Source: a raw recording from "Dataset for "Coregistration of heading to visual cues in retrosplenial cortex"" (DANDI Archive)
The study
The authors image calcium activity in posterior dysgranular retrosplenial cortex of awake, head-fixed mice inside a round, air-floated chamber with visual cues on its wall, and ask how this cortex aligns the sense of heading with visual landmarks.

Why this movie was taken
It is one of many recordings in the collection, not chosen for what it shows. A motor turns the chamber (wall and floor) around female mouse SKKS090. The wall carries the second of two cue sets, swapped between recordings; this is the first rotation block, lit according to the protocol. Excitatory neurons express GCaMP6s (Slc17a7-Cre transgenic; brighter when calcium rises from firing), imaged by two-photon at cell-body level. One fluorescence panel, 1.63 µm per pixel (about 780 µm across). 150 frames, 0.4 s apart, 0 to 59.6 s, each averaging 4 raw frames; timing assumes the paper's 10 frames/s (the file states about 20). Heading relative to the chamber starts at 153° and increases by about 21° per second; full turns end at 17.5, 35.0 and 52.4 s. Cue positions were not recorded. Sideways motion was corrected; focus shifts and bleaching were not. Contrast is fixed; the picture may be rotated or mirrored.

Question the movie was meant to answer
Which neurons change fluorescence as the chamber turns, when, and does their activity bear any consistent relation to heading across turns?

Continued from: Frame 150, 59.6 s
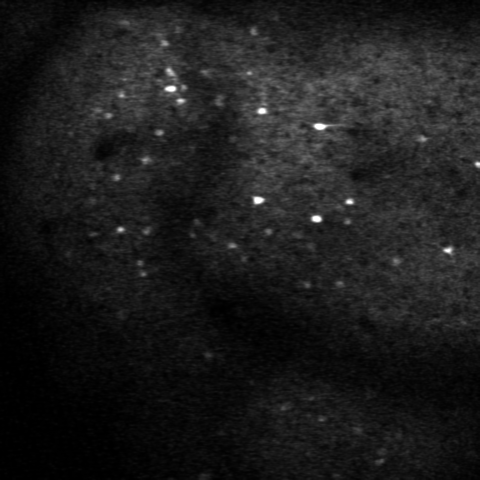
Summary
Excitatory neurons in this cortex combine visual input with heading signals, and GCaMP6s reports their firing as calcium that rises in fractions of a second and clears over about a second. Because the head was fixed, wall cues and floor motion had to carry any rotation signal.

Through almost three and a half turns, small sets of neurons brightened and faded in staggered order, best explained by separate bursts. A few somata stayed bright at nearly all headings. The close pair seen at the start did not: one member was lost by about 5.6 s, and the other went dark near 14 to 17 s and again near 30 to 35 s.

At 32.0 s and 56.8 s many cells appeared and vanished together. The neuropil texture between cells changed in the same frames and looked alike at the two times, so the brain most likely moved axially to a similar depth. Smaller shifts probably occurred near 7.6, 12, 44 and 48 s.

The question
Single cells do not answer it convincingly, but the population gives a modest yes. In traces from 134 somata, with slow drift and the two large shifts removed, activity patterns one and two turns apart resembled each other (mean correlations about 0.13 and 0.08; near zero or negative at most intermediate lags). Matching each frame to patterns from the other turns recovered heading with a median error of about 17° (chance 90°), 71% of frames within 45°. This failed when a 14 or 21 s period was assumed, and neuropil between cells recovered little (error 74° to 81°). The effect was carried mainly by a minority of cells: without the 20 most repeatable, the error rose to 57°. Heading tuning, a visual response to a passing cue, or movement repeated at each angle could produce it; three turns cannot separate these.

The best single cells are imperfect. A central soma rose near 240° to 280° on the first, second and fourth passes but barely on the third. A soma by the dark patch beyond the dark band flared near 310° to 340° on three turns, but also near 120°, and its third flare coincided with a small shift. The earlier candidate, bright at 12 and 48 s, fails: it stayed bright beyond 130° on the first turn and was faint at 40° to 60° on the second.

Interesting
1. Several somata are clear at 12.0 s, but they overlap more with those clear at 32.0 and 56.8 s (91° and 243°) than with those at 48.0 s (60°). A shared focal depth is likelier than an ensemble active near 40° to 60°. Volumetric imaging or a static red label would settle it.

2. The surviving member of the close pair was bright at 153° when recording began and switched on near 158° and 178° on the next two turns, but then stayed active far beyond those angles. It may be triggered by a cue and then fire on, or this may be chance. Confidence is low; many more turns, with the cues rotated, would test it.

3. A neuron near the lone bright central soma was dim at 0.0 s, bright by 0.8 s, sustained for about 34 s, then weaker and variable. It probably entered sustained firing as rotation continued, though early focus settling may have helped. Stationary-chamber controls would help.

